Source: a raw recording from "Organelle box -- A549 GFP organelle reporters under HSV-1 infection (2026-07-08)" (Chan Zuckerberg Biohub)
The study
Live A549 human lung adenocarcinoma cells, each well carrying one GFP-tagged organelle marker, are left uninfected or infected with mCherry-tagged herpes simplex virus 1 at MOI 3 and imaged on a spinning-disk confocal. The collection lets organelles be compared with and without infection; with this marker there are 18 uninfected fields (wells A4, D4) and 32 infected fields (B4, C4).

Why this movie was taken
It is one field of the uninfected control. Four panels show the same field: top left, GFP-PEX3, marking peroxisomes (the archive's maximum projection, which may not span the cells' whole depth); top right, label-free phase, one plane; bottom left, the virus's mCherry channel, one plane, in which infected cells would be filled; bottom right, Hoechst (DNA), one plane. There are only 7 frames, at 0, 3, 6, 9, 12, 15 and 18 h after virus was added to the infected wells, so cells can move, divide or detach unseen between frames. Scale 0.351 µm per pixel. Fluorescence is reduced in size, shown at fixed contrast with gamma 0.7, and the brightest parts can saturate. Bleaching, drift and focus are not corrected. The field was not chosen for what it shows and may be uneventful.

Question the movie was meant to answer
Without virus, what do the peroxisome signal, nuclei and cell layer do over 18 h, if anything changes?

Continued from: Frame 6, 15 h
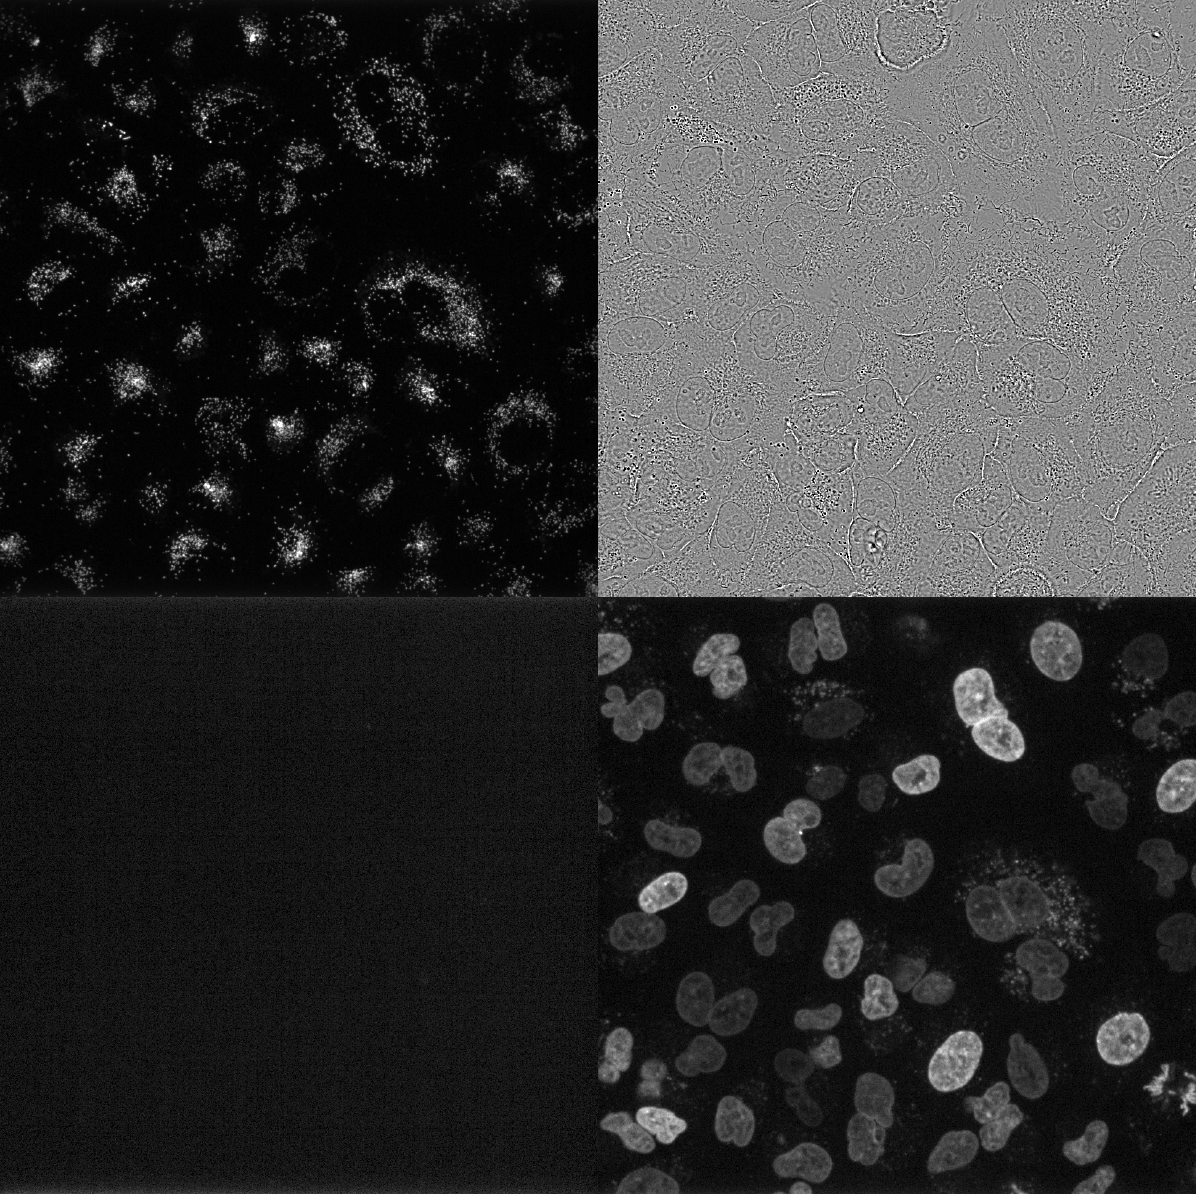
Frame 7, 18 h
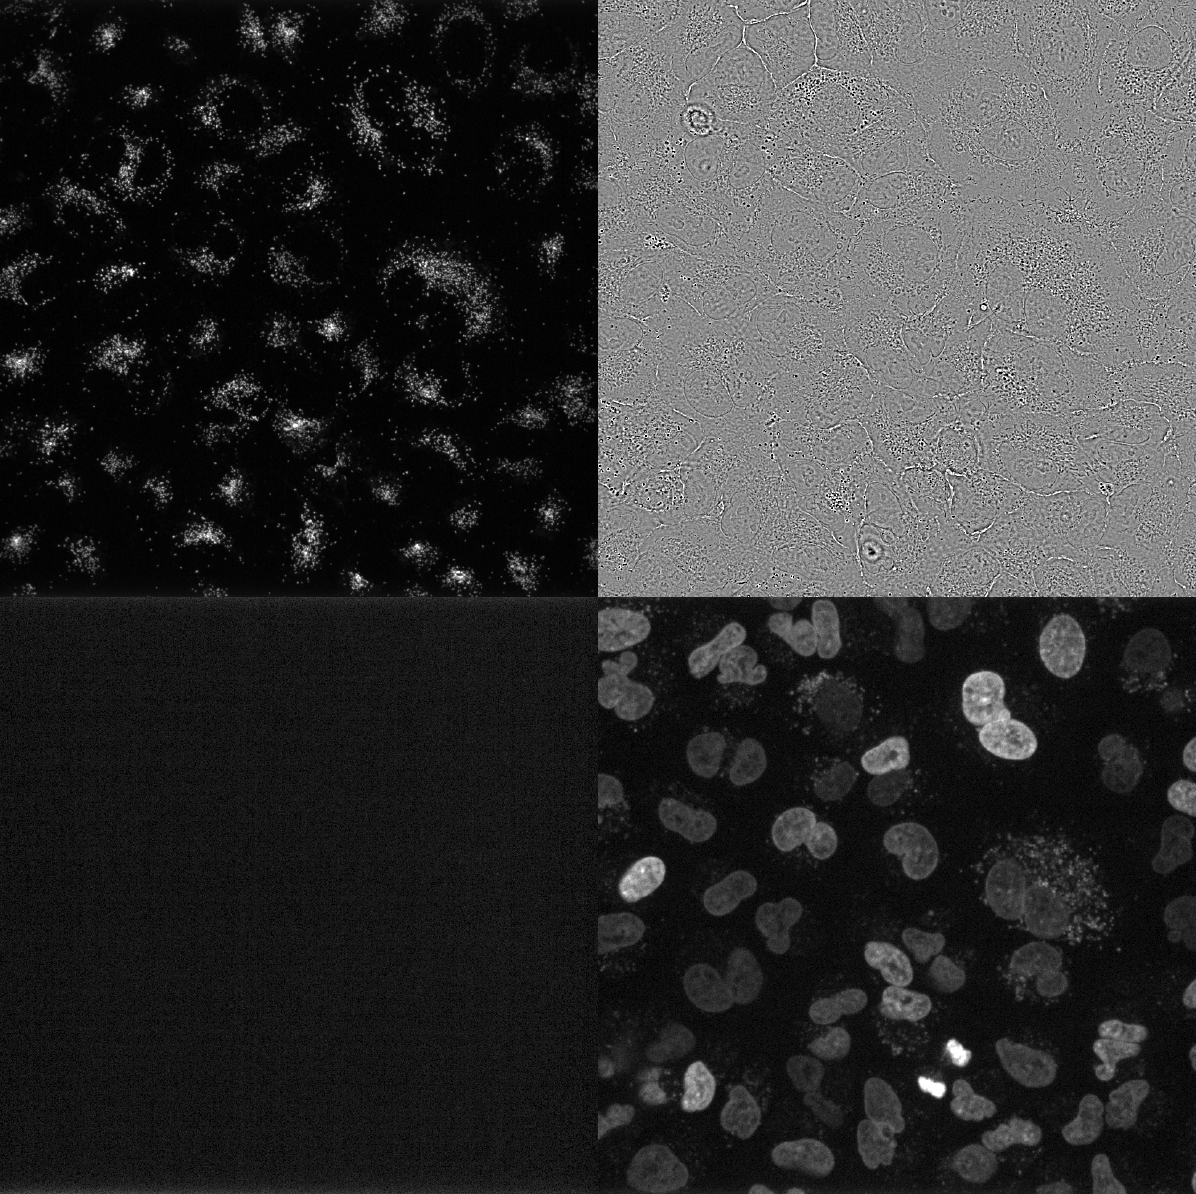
The uninfected layer is still dividing at 18 h, and the frames now catch a cell finishing division. Where a large, bright nucleus lay at 15 h, two compact, intensely Hoechst-bright masses of nearly equal signal sit about 15 µm apart, each within its own outline and with a cell border between them, as in telophase with cytokinesis under way. Equal paired masses fit division better than apoptotic fragmentation. Their peroxisomes have already gathered into two small clusters on the sides facing each other, while the chromatin is still condensed, so regathering need not wait for interphase nuclei.

Nearby, another bright, round nucleus has been replaced by two closely stacked, lobed ones, probably daughters, and its peroxisome ring by two smaller groups. The rounded cell at the top has flattened, leaving dim interphase nuclei and gathered peroxisomes, which supports mitosis. Near the right-edge mitotic cell's position, a compact cluster has replaced loose puncta.

The two presumed binucleate cells keep their paired nuclei; the pair seen at 3 h near the first metaphase cell also still shares one peroxisome band, with no clear border between. With mCherry empty, peroxisomes have rearranged cell by cell. Across the sheet, total GFP has held while nuclei increased, so each nucleus now has about a third less GFP signal than at 0 h.

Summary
A549 cells kept dividing and spreading without virus, while each cell arranged its GFP-PEX3-marked peroxisomes in its own way. In interphase, most peroxisomes gathered beside or around the nucleus, probably through microtubule transport. Cells that rounded for mitosis mostly had scattered puncta instead, as seen at 0, 3, 9, 12 and 15 h, and likely daughters usually later had clusters of their own. PEX3 helps build peroxisomal membrane, so inheriting these organelles should give each daughter a starting stock.

Cells advanced into the gaps, which fell from about 13% of the field at 0 h to under 3% at 6 h and none by 12 h. Division continued after closure. Three cells were rounded or had condensed chromatin at 15 h, and at 18 h two equal chromatin masses with a border between them mark probable telophase. Nuclei in the field rose from roughly 45 to 70 by eye, mostly through division, though migration across the field edge may contribute. Two apparently binucleate cells kept their paired nuclei throughout, and a third such pair persisted from 3 h. The mCherry channel stayed empty.

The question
Partly answered. Without virus, the layer became continuous and more crowded, with more, often smaller nuclei by 18 h. Peroxisomes rearranged cell by cell, mainly around mitosis. Total GFP per field stayed within about 5% of its 0 h value while resolved puncta rose about 45%, roughly in step with nuclei, and their median brightness fell about 30%. Puncta rose and dimmed likewise in two other uninfected fields, one from another well. Peroxisome numbers may therefore keep pace with division while tagged PEX3 is shared among more of them, but bleaching, and less crowding that lets more puncta be resolved, could contribute. Nuclear Hoechst also dimmed by about 40% and cytoplasmic Hoechst puncta roughly tripled, with similar trends in those controls, so such drifts alone do not indicate infection; nor do nuclear lobing and uneven Hoechst, present from 0 h. Most divisions fell between frames and are inferred from pairs. Saturation, fixed planes and the projection's depth limit the measurements, and this control cannot show what HSV-1 changes.

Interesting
1. The timing of peroxisome regathering seems to vary. A mid-layer pair had interphase nuclei with loose puncta at 12 h, then compact clusters at 15 h, yet the 18 h telophase pair had facing clusters while chromatin was still condensed. In other cells, peroxisomes associate with spindle poles and then surround reforming nuclei [PMC6664238]. Confidence is moderate for mitotic dispersal and low for any general delay. Image every 5 minutes with tubulin and centrosome markers, then perturb dynein.

2. Dim nuclei often accompany cytoplasmic Hoechst puncta, which increase over the sheet and form a dense cloud in the large binucleate cell by 15–18 h. Lysosomes may trap dye, efflux through ABCG2 may limit nuclear staining, or dye may be diluted by division or bleached. The association is fairly clear; its cause is not. Add a lysosome marker, inhibit ABCG2 and measure DNA content independently.

3. Two presumed binucleate cells persisted for 18 h without dividing, each with a broad peroxisome field. A third pair appeared at 3 h near the first metaphase cell and still shared one peroxisome band, without a clear border, at 18 h. It may be a failed cytokinesis, but its parentage is uncertain. p53–p21 arrest of such cells is possible, but so is a long cycle. Confidence in binucleacy is moderate, in arrest low. Use a membrane marker, p21 reporter and EdU, and count such cells before attributing multinucleation to HSV-1 fusion.

